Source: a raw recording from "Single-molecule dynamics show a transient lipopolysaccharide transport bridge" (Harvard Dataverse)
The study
The authors film single dye-labelled subunits (LptA, B, C, D or E) of the machine that carries LPS from the inner to the outer membrane of bacteria (live Escherichia coli, inferred), under several conditions including induced expression of altered Lpt proteins.

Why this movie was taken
It is one of many recordings made to track molecules with and without an arabinose-inducible LptC-LptA fusion protein. This is the uninduced control, without arabinose. Grey spots are LptB, the cytoplasmic ATPase of the inner-membrane complex (subunit inferred from strain numbers; tag and exact dye unknown). TIRF lights only the cell side next to the coverslip, and cell outlines are not shown. 150 frames, 0.10 s apart, 0 to 15.2 s, are the start of a 41 s recording; no stimulus is recorded. One 30.7 µm square, cropped for being spot-rich, 0.080 µm per pixel, no scale bar. Lightly smoothed, static background subtracted, fixed contrast (brightest objects saturate), no bleach or drift correction. Spots are diffraction-limited and can vanish by bleaching, blinking or leaving the lit zone; some may be dye on the glass. Brightness and spot counts cannot be compared between movies.

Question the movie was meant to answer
How do labelled LptB molecules behave over time without fusion induction, as a reference for induced cells?

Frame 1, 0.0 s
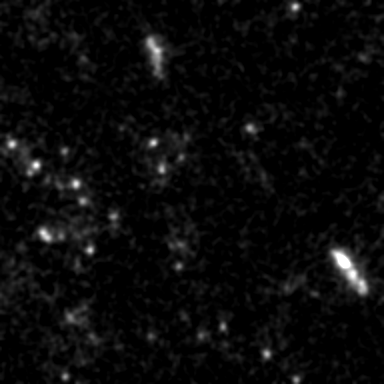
The machine being filmed moves newly made LPS from the inner membrane of E. coli to the cell surface. From other work, two LptB ATPases sit on the cytoplasmic face of LptF and LptG. Their ATP cycle drives LPS out of the inner membrane and up through LptC, a periplasmic bridge of LptA, and LptD/E in the outer membrane. An inner-membrane complex free of the bridge should diffuse along its membrane, whereas a bridged one should be held more firmly, so the motion of LptB can report on its assembly state. LptB not bound to a complex would probably move fast enough in the cytosol to blur within a frame. Here the LptC-LptA fusion is uninduced, so the recording gives the reference behaviour.

At the start, LptB labels form sparse separate spots, some paired, consistent with a few labelled molecules per lit cell surface; the faint haze around them could be mobile or out-of-focus label or cell background. Two elongated objects, about 3.5 and 4.5 µm long, fit single rod-shaped cells carrying much more label, with several unresolved foci, though why they are brighter is unclear. One frame cannot separate held from diffusing LptB, or exclude dye on the glass.

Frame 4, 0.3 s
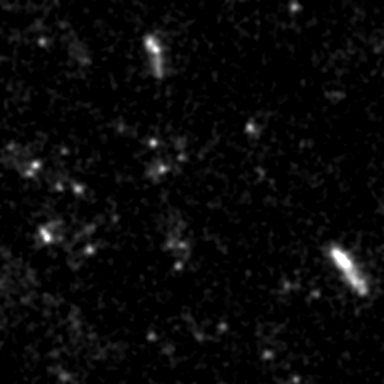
LptB already splits into two behaviours within 0.3 s. Most distinct spots, including the close pairs, hold their place to within roughly a spot width. That is what complexes anchored through the LptA bridge to the outer membrane would do, although LptB held by something else or dye on the glass would look the same over so short a time.

Other labels do not stay put. One bright LptB spot shifts by about 0.4 µm while its near neighbours stay fixed, so drift of the whole field cannot explain it; an unbridged inner-membrane complex diffusing is a likely cause, but a swap between two molecules is possible. Another brightens at 0.1 s and is largely gone by 0.2 s, and one near the field's edge fades sharply after the first frame. Bleaching, blinking or rapid escape could each do this.

The two heavily labelled cells also mix steady and changing label inside an unchanged outline. In the smaller, two foci toward one end keep their sites while signal toward the other end comes and goes. In the larger, one half stays brightest and the other half fluctuates. Mobile label would do this beside a held pool, though overlapping blinking would also contribute.

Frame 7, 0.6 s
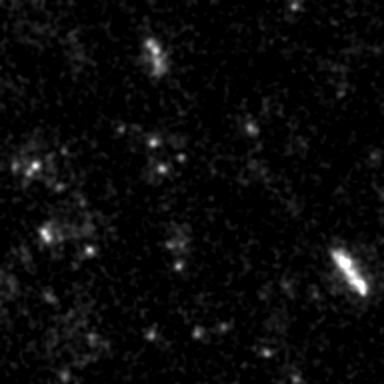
Most LptB labels remain confined through 0.6 s. The two close pairs, the isolated spot beside the lower pair and several others across the field stay within about a spot width. This strengthens the case for a held population, which would suit bridged complexes, but label stuck to the glass is still not excluded.

The clearest change is between the two pairs, where two LptB labels stood about 1.5 µm apart at 0.0 s. The lower one went dark at once, apart from a trace at 0.2 s, while the upper one settled and stayed visible to 0.4 s. At 0.5 s the upper label is gone and a dimmer spot shows within about 0.1 µm of the lower label's first site, fading again by 0.6 s. Two labels blinking in turn near their own sites explain this better than one molecule stepping 1 µm, though brief exits from the lit zone are possible. Another isolated spot disappears by 0.4 s with its path untraceable, as bleaching, blinking or escape could produce.

In the heavily labelled cells, label brightens toward the dimmer end of the larger rod, whose other half stays bright, and spreads more evenly in the smaller one, consistent with some mobile or blinking molecules beside steadier ones.

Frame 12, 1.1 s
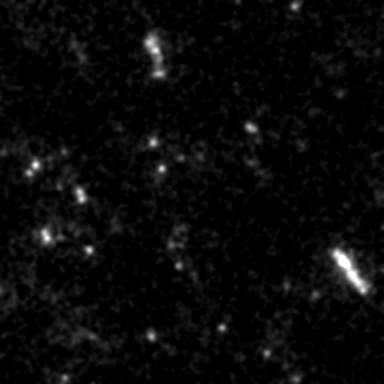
Both LptB labels between the two pairs are visible again. The lower one reappears at its old site at 0.7 s, and the upper one about 1 µm away at 0.9 s, near where it had gone dark. Both persist to 1.1 s while their separation narrows to roughly 0.6 µm. These are probably two labels in one cell, with at least one moving slowly, as a membrane-bound complex might. The return of each near its own earlier place supports blinking, or brief exits from the lit zone, over exchange with fast-diffusing LptB.

The original pairs and their isolated neighbour remain confined past 1 s, extending the evidence for a held population, bridged or otherwise. In the lower field, one LptB spot fades by 0.8 s while its neighbour stays put, so focus loss across the field is unlikely; bleaching, blinking or escape fits. In the smaller heavily labelled cell, a focus gathers at the dimmer end from about 1.0 s while two foci toward the other end remain, so only part of its label is changing.

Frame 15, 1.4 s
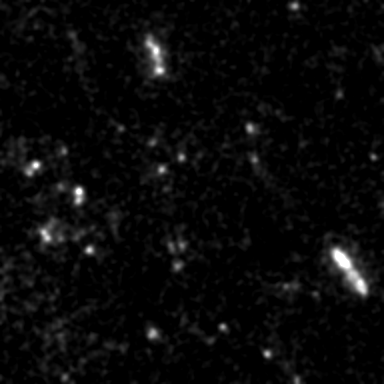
Two LptB labels lying close together, probably in one cell, now behave differently. Between the two original pairs, the brighter label holds its place to within about 0.1 µm. The other shifts by nearly 0.5 µm between 1.2 and 1.3 s, then comes partly back, so the gap neither keeps narrowing nor opens steadily. This back-and-forth suits an unbridged inner-membrane complex diffusing beside a held, perhaps bridged, one. However, their images overlap, so blinking of a third label could mimic part of the step.

The upper original pair stays in place while its dimmer member flickers, so changing brightness there need not mean movement. Near the middle of the field, one LptB spot fades at 1.4 s with its neighbour still in place; bleaching, blinking or escape could explain it.

In the smaller heavily labelled cell, the new focus near the dimmer end persists to 1.4 s within about 0.3 µm, so this label is not exchanging from frame to frame. The larger rod briefly shows two bright regions with a dimmer middle; one such frame is not evidence of lasting polar enrichment.

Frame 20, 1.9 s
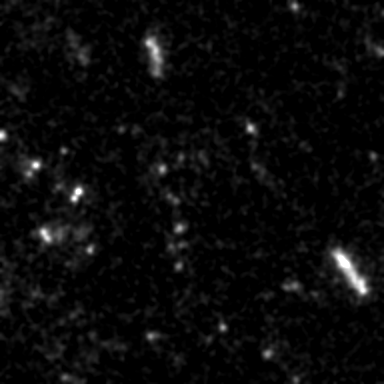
The mobile LptB label between the two original pairs makes one more short move and then settles. It shifts by about 0.35 µm to a new side of its brighter partner between 1.5 and 1.6 s, then stays within roughly 0.2 µm through 1.9 s, while the partner hardly moves. Movement followed by a pause suits an inner-membrane complex that diffuses and is then held, perhaps by joining a bridge, but slow diffusion or localization error from overlapping images could look the same over four frames.

The original pairs remain in place, and so does the isolated neighbour, whose brightness varies from frame to frame but never approaches a dark state. Faint label beside the lower pair keeps changing shape, probably LptB moving too fast to resolve. Near mid-field, a label appears at 1.8 s and persists at 1.9 s; arrival or recovery from a dark state fits.

In the larger heavily labelled cell, the two-region pattern is gone by 1.9 s, but the brighter region has kept its place and strength. Only the dimmer half changes, so a steady pool lies beside a changing one. The smaller cell loses its end focus by 1.7 s while the foci toward its other end stay.

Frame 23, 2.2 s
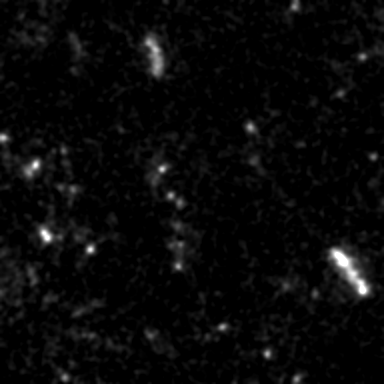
The two LptB labels between the original pairs drop out one after the other. Both are still clear at 2.0 s. The formerly mobile one is almost gone at 2.1 s, and its brighter partner, still within about 0.2 µm of its place, fades to a weak trace at 2.2 s. Bleaching or blinking fits these abrupt losses. Escape from the lit zone or release into fast diffusion is also possible, but no path is visible. The mobile label's pause therefore lasted only about 0.5 s, too short to tell capture by a bridge from slow diffusion.

The original pairs and their isolated neighbour stay in place through these losses, extending the held population past 2 s and excluding drift or a general loss of focus. Near mid-field, two LptB labels show about 0.9 µm apart; one dims at 2.1 s and recovers nearly in place by 2.2 s, so it may be blinking.

In the larger heavily labelled cell, signal again changes in the dimmer half while the brighter region stays.

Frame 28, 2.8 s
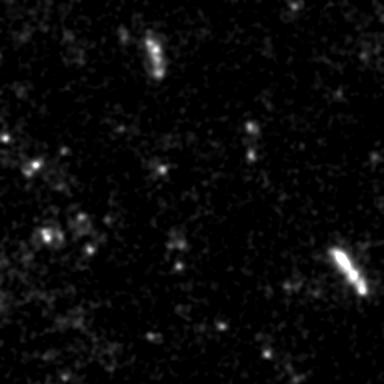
A LptB label becomes trackable near the isolated neighbour of the lower pair. It emerges faintly at 2.4 s, is clear at 2.6 s and has shifted by about 0.4 µm by 2.7 s. At 2.8 s only a weak trace remains near there, while a brighter spot appears about 2 µm away, on the side toward the lower pair but still about 3 µm from it. The small shift fits slow diffusion of an inner-membrane complex. The larger change is more likely a second label appearing than one molecule jumping, given the trace left behind.

Near mid-field, faint, spread-out LptB signal sharpens into a spot at 2.8 s, about 2.3 µm from a label that stays put. A mobile molecule slowing would do this, but one frame cannot exclude blinking or a focus change. Two central labels fade in turn, by bleaching, blinking or escape.

Both original pairs and the lower pair's neighbour hold position to 2.8 s, so the confined population persists, still without proof that the bridge is what holds it.

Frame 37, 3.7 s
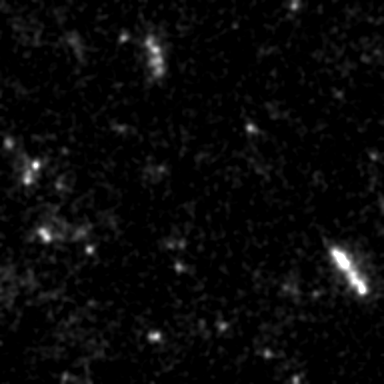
One central LptB label that had kept its site to within about 30 nm since the start is lost between 3.6 and 3.7 s. Abrupt loss with no visible path fits bleaching of a single dye better than slow diffusion, though unbinding and fast escape is not excluded.

LptB may also be present in a fast, spread-out form. Beside the smaller heavily labelled cell, a faint rod-shaped signal up to about 4 µm long has been there from the start and flickers from 3.1 to 3.7 s. A few LptB molecules crossing much of a cell within one exposure would do this, probably free in the cytosol, but steady cell background is possible too. Near mid-field, the label that sharpened at 2.8 s dims by 2.9 s and is only faint by 3.3 s, so any slowing was brief, or the label bleached or blinked.

In the upper original pair, both LptB labels hold. Another label appears about 1 µm from the dimmer member at 3.3 s and closes to about 0.6 µm by 3.7 s in small steps, as an unbridged inner-membrane complex beside held ones would. In the lower pair, one member shifts by about 0.25 µm while its partner stays. The isolated neighbour remains confined.

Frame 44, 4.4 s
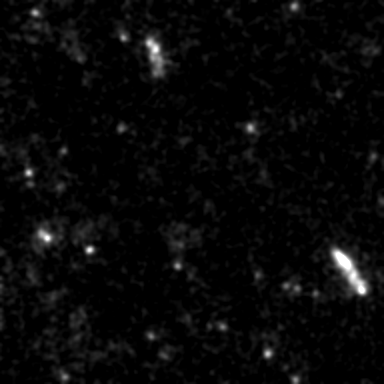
The upper original pair now resolves into at least three LptB labels, and the brightest is lost in about one frame. From 3.9 to 4.3 s three spots stand roughly 0.7 to 0.9 µm apart; by 4.4 s the long-held brightest one is gone while the other two remain close to their places. An abrupt loss without a visible path favours bleaching or blinking of one dye over slow diffusion, though unbinding followed by fast escape is not excluded. The middle label keeps its site throughout, while the third moves toward it until 3.8 s and then backs away by about 0.6 µm, as a diffusing inner-membrane complex beside a held one would.

The isolated neighbour and one member of the lower pair stay confined past 4 s, but the other member wanders by 0.2 to 0.4 µm, with diffuse LptB signal still changing around it, so held and mobile label probably coexist there. In the lower field, a label beside a held one is gone by 3.8 s, and another shows about 1.8 µm away from 4.0 s, too far to link with confidence; the held one stays. In the smaller heavily labelled cell, a bright focus moves about 0.5 µm along the rod between 3.8 and 4.4 s, so some of its LptB is mobile.

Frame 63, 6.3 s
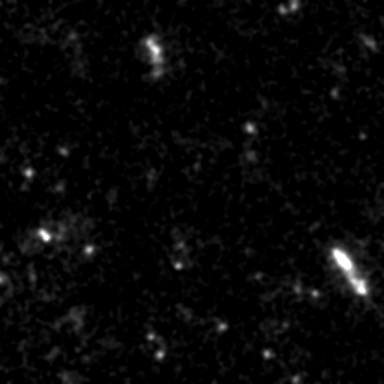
LptB keeps showing held and changing populations, and the held one now extends past 6 s. The isolated neighbour keeps its site and brightness, and one member of the lower pair stays within about 0.1 µm. Its partner does not: it swings out by about 0.4 µm by 4.6 s and is back by about 5.2 s, as a loosely held or slowly diffusing complex would. Diffuse label around the pair keeps shifting. Persistence of the others fits bridge-anchored complexes, but equally dye on the glass.

In the upper original pair, only the middle label remains clear; the one below it is lost by 4.7 s, probably by bleaching or blinking. Between the pairs, a label appears at 5.3 s, and a brighter one about 1.2 µm away from 5.8 s is gone by 6.3 s. These could be one LptB slowing intermittently or separate labels. In the lower field, a label is clear by 6.0 s beside a held one and persists at 6.3 s.

The larger heavily labelled cell stays brightest toward the same end throughout, so some of its label may be lasting there, although saturation hides exchange.

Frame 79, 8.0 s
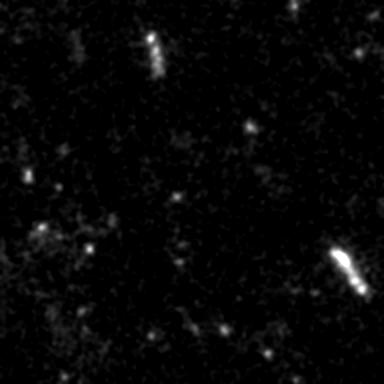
LptB that had looked firmly held now starts to move. In the lower field, a label that had kept its site to within about 35 nm since the start begins to shift at about 7.5 s and has moved roughly 0.35 µm by 8.0 s, while the held labels on either side stay put. Loss of an anchor, as when a bridged complex lets go, would do this; dye stuck to the glass would not.

In the lower pair, the gap opens from about 0.5 to 0.85 µm between 6.3 and 7.1 s, almost all by the member that had been wandering; the isolated neighbour does not shift. This is slow for free cytosolic protein and suits an inner-membrane complex diffusing or held only loosely, though a third, overlapping label could mimic part of it. The partner is gone by 7.4 s, probably by bleaching or blinking, and the remaining label dims by 8.0 s.

The isolated neighbour holds its site past 8 s, so a held population persists. Elsewhere in the lower field, one of two neighbouring labels is lost by 7.4 s, returning only briefly at 7.8 s. Near mid-field, a label faint at 6.8 s is joined at 7.6 s by another about 0.7 µm away, and only the newcomer's site is bright at 8.0 s.

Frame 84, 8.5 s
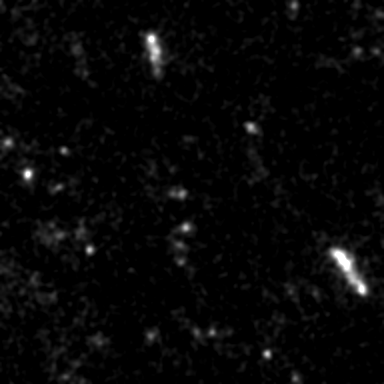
The lower-field LptB label that had begun to move keeps going and is then lost. By 8.4 s it lies about 0.7 µm from the site it had held for 7 s, a drift equivalent to roughly 0.07 µm²/s; at 8.5 s it is gone and a spot shows about 1.3 µm further on, which could be the same molecule or another. A held complex released into slow membrane diffusion fits, although the cause of release is not visible.

In the lower pair, the surviving member brightens at 8.2 s and stays within about 0.3 µm until 8.3 s. It is then faint at 8.4 s and gone at 8.5 s, leaving diffuse LptB signal. Bleaching, blinking or release would all fit. The isolated neighbour still does not move. In the upper original pair, a second spot 0.5 µm from the held label merges with it by 8.4 s as the site brightens, as if two LptB labels now overlap.

Near mid-field, one LptB spot elongates at 8.3 s and resolves into two, about 0.65 µm apart by 8.5 s, as when one complex diffuses away from another, though a second dye lighting up is equally possible. Below it, a third label joins two others, forming a row of about 2.8 µm, probably in one cell.

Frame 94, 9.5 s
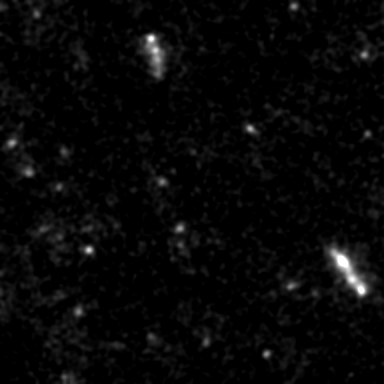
LptB labels turn over quickly here, while the lower pair's isolated neighbour and the steadily held lower-field labels stay within a spot width to 9.5 s. The held label of the upper original pair never goes dark: its site falls back by 8.7 s to the brightness of one label, rises again at 9.2 s and falls by 9.4 s. A second dye at nearly the same place switching on and off fits better than unbinding. Each complex holds two LptB subunits, so this could be the second dye of one complex, but this is a guess. At the field's lower edge, a label held since the start vanishes in one frame at 9.1 s, as a single bleached dye would.

In the mid-field row, the top label fades at 9.0 s and returns, creeping to about 0.4 to 0.5 µm from its old site. Slow diffusion of a membrane complex fits, as does a second label. The other two weaken, the lowest gone by 9.3 s. The doublet above loses one member by 8.7 s and the other by 8.8 s, too soon to support my suggestion of separating complexes.

Beside the larger heavily labelled cell, faint LptB signal sharpens at 8.7 s and persists near one site to 9.5 s, consistent with a mobile molecule being held, or with dark-state recovery.

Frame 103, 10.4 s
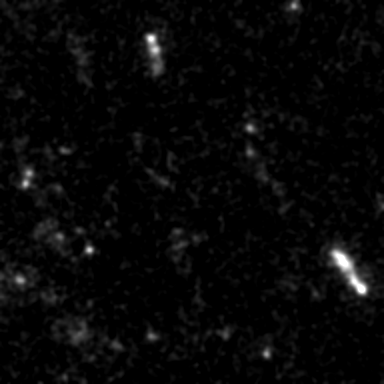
LptB continues to switch between sharp spots and spread-out signal around a small held set. The lower pair's isolated neighbour and the held lower-field label both stay within a spot width to 10.4 s, so neither drift nor general focus loss explains the changes elsewhere.

The label beside the larger heavily labelled cell remains near one site until about 10.1 s, then blurs at 10.2 s and leaves only faint signal. That fits an LptB held for about 1.4 s and then released, but bleaching over cell background would look similar. About 2.8 µm from the isolated neighbour, a label shows at 9.6 s, is missing at 9.8 s, returns bright roughly 0.5 µm away at 10.0 s and fades, through blinking with slow diffusion or as separate molecules.

Near the upper original pair, one spot elongates and resolves into two about 0.9 µm apart, suggesting two labels in one cell. The rod-shaped faint signal beside the smaller heavily labelled cell is still there, dimmer than at the start, and a similar streak flickers near mid-field. Fast LptB partly bleached by now would fit, as would fading cell background.

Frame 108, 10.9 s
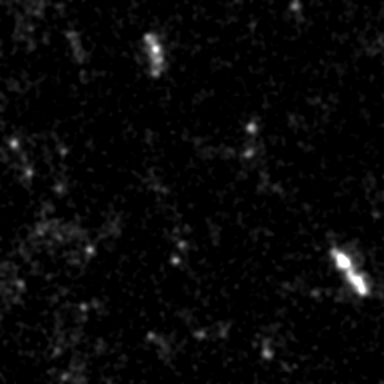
Inside the two heavily labelled cells, LptB changes in steps rather than by continuous mixing. In the smaller one, the bright focus near one end is lost at about 10.8 s, leaving the focus nearer the middle, which does not move, as the brightest. In the larger one, a second bright region appears at about 10.7 s in its dimmer half and stays to 10.9 s. Sudden loss in place fits bleaching or release of a held label, and sudden gain fits capture or recovery from a dark state.

In the mid-field row, the middle LptB label keeps its site, and another becomes clear about 1.3 µm away at 10.8 s, close to where the lowest label of the row had been. A dye leaving a dark state or a mobile complex being held there are both possible.

Near the upper original pair, the doublet that had just resolved loses its lower member by 10.7 s, while the upper one stays put. Fading in place favours bleaching or blinking. A new label about 2.5 µm away at 10.9 s, near a site occupied until 10.3 s, may be blinking rather than arriving.

The lower pair's isolated neighbour and the held lower-field label keep their sites past 10.9 s.

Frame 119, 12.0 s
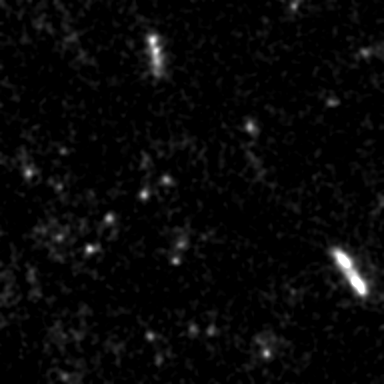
LptB becomes newly visible as two labels that behave differently, between the lower pair's isolated neighbour and mid-field. Both emerge by 11.6 s, about 1.8 µm apart. One stays within roughly 0.35 µm, while the other moves about 0.8 µm between 11.8 and 12.0 s, dimmer at a point between at 11.9 s. A track like that suits an unbridged inner-membrane complex beside a more firmly held one, though a swap of labels is possible. A third label nearby appears at 11.9 s.

Well below the isolated neighbour, an LptB label is bright at 10.9, 11.3 and 11.8 s and faint or missing between, mostly within about 0.35 µm but shifting by about 0.4 µm at 11.5 s. Blinking of a label that is only loosely confined fits, as would more than one molecule.

The two labels clear in the mid-field row at 10.9 s keep their sites to 12.0 s, the upper one flickering. The isolated neighbour also holds past 12 s. In the smaller heavily labelled cell, signal near the end from which the focus was lost brightens again from about 11.6 s, beside the unmoved central focus. In the larger one, the second bright region that appeared at 10.7 s is still in place, so that label is held.

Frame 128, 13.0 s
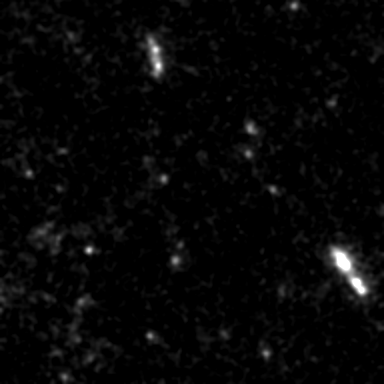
LptB labels between the isolated neighbour and mid-field are held briefly, then lost. The two that emerged by 11.6 s keep a gap near 2.1 µm through 12.4 s, so the one that had stepped about 0.8 µm has paused, or the step was a label swap. Both are gone at 12.6 s. One returns within about 0.2 µm by 13.0 s, fitting blinking of a confined molecule. The third label blurs at 12.2 s, resharpens within about 0.3 µm, peaks at 12.6 s and is gone by 12.9 s; release, bleaching or blinking could end it.

Between the two heavily labelled cells, spread-out LptB signal below a held spot gives way to two labels, one from 12.6 s and another sharp by 13.0 s. Mobile LptB slowing is possible, as are dyes recovering from dark states.

The isolated neighbour still holds. In the smaller heavily labelled cell, a focus brightens in the formerly dimmer half from about 12.5 s and shifts by a few tenths of a micrometre, while the central focus stays, so mobile and held LptB seem to share one cell. In the larger one, the second bright region keeps its place.

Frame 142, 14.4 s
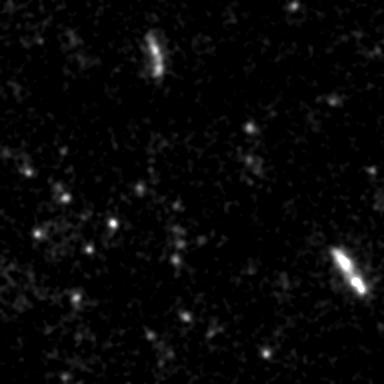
LptB reappears close to where the lower pair had been. A faint spot there from 13.6 s is sharp and bright by 14.2 s, about 0.6 µm from the last position of the pair's longer-lived member, and stays to 14.4 s. A mobile complex being held again fits, as do a dye recovering from a dark state and a new arrival.

Near the isolated neighbour, other labels alternate between sharp and lost signal at recurring sites. A bright label at 13.2 s blurs at 13.5 s, is absent at 13.8 and 13.9 s, and returns within about 0.35 µm by 14.2 s, brightening further by 14.4 s. This favours blinking of a confined LptB, though a new arrival is possible. A second label, toward the lower field, is sharp at 13.2 s, elongated at 13.5 s and only haze at 13.7 s. It is back within about 0.5 µm by 13.9 s, then stays near there, so release and recapture fit as well as blinking of two neighbouring dyes. The isolated neighbour itself holds past 14 s.

Between the heavily labelled cells, the label first sharp at 13.0 s stays within a few tenths of a micrometre through 13.9 s and is gone by 14.2 s; its path is unseen, so bleaching or blinking is likelier than slow diffusion.

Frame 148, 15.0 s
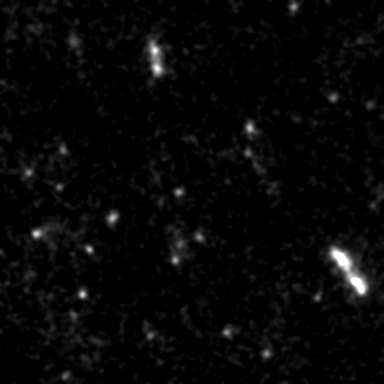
One LptB label near mid-field now gives the clearest track of a slowly moving molecule. It travels about 1.2 µm between 14.4 and 14.9 s in a run of small steps, mostly 0.2 to 0.4 µm, and stays trackable in each frame. A swap between dyes explains such a graded path poorly. The steps correspond to roughly 0.2 µm²/s, a little below the 0.4 µm²/s measured for a single-helix protein in the E. coli inner membrane (PMC4276291), so an unbridged inner-membrane complex diffusing along its cell fits well. The one-way course over so few steps can be chance.

Near the lower pair's isolated neighbour, the bright label that returned by 14.2 s stays put until 14.7 s, then shifts about 0.4 µm by 14.9 s, so it is not rigidly held. Below it, another LptB creeps about 0.6 µm in all, dimming at 14.8 and 14.9 s before recovering, as slow diffusion plus blinking would produce. The isolated neighbour keeps its site to 15.0 s, excluding drift.

In the larger heavily labelled cell, the two bright regions around a dimmer middle remain, as they have since about 10.7 s, so this label is probably held, though saturation limits interpretation. In the smaller one, a focus moves back and forth by about 0.5 µm beside the steady central one.

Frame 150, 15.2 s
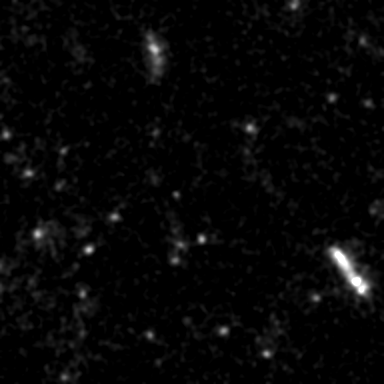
LptB ends this excerpt still in a mixture of held, slowly moving and spread-out forms. Most labels across the field stay within about a spot width over the last 0.2 s, so the losses elsewhere are not drift or general defocus. In the upper right of mid-field, a label about 1.9 µm from a held one is still clear at 15.1 s and nearly gone at 15.2 s; bleaching, blinking or release would fit. A new label appears at the field's edge at 15.1 s and keeps its site.

The smaller heavily labelled cell loses its sharp foci at 15.1 s, leaving signal spread along the rod, and regains one by 15.2 s, as mobile or blinking label would produce. In the larger one, the second bright region is still in place at 15.2 s, more than 4 s after it appeared, which suits held rather than freely mixing label.

As a reference without fusion induction, LptB is thus not uniformly immobile. Bridge-held complexes beside unbridged ones remain a plausible explanation, but these frames neither prove the bridge nor give the proportions.

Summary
LptB is the ATPase that drives LPS out of the inner membrane; from other work, LptA then bridges the complex to the outer membrane. Over 15.2 s of uninduced recording, LptB label showed three behaviours. Some labels held: nine, including the isolated neighbour of the lower pair, kept their sites to within about 60 nm (standard deviation) throughout, which argues against drift. Other held labels vanished abruptly, within about a frame (3.7, 4.4 and 9.1 s), as single dyes do. Some moved slowly: a mid-field label travelled about 1.2 µm in small steps between 14.4 and 14.9 s, roughly 0.2 µm²/s. One label did both: in the lower field it held for over 7 s, then shifted about 0.7 µm between 7.5 and 8.4 s before it was lost. A third part was faint, rod-shaped signal present throughout, which could be fast LptB or cell background. Some labels returned near old sites, so blinking and bleaching explain much of the turnover. The two heavily labelled cells combined steady and moving foci; in the larger, a second bright region appeared at 10.7 s and stayed.

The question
The movie answers partly. Without induction, labelled LptB is mixed: many distinct labels stay confined, a few move slowly, and some signal is too fast or diffuse to resolve. The held labels are clearest across 0.0, 6.3, 10.9 and 15.2 s, slow movement at 6.3–7.1 and 14.4–14.9 s, and a change from held to moving at 7.5–8.4 s. Bridged and unbridged complexes could produce these behaviours, but the frames cannot show that a bridge holds any label or exclude dye on the glass for the labels that never moved. In another uninduced recording with cell outlines, seven of nine labels visible almost throughout lay on cells, so most such label there was cell-associated. Proportions and lifetimes are not established, because bleaching and blinking end many tracks and the field was chosen for being spot-rich. An induction effect needs matched analysis of induced cells.

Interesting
1. Several LptB labels hold one site for 15 s without bleaching, while one held label starts to move after 7 s. The permanent ones could be very stable bridged complexes or stuck dye; the one that moves cannot be stuck dye, but why it moved is unknown. Untagged cells given the same dye, a membrane outline and LptA depletion would separate these: bridged LptB should be released, glass-bound dye should not.

2. Labels reappear at or near old sites, as between the original pairs at 0.5–0.9 s, about 2.8 µm from the isolated neighbour at 13.2–14.2 s, and near the lower pair's former place from 13.6 s. Blinking is my favoured explanation for short gaps; repeated capture at preferred sites is possible, with low confidence. Varying laser power would help, since blinking should follow it, as would two-colour LptB labelling.

3. Two cells carry far more label than the rest, yet part of it stays fixed. They could have higher expression, with some LptB in held complexes, or damaged envelopes that take up more dye. The difference is clear, the cause unknown. A viability stain and a constitutive expression reporter would distinguish these, with lower exposure to avoid saturation.

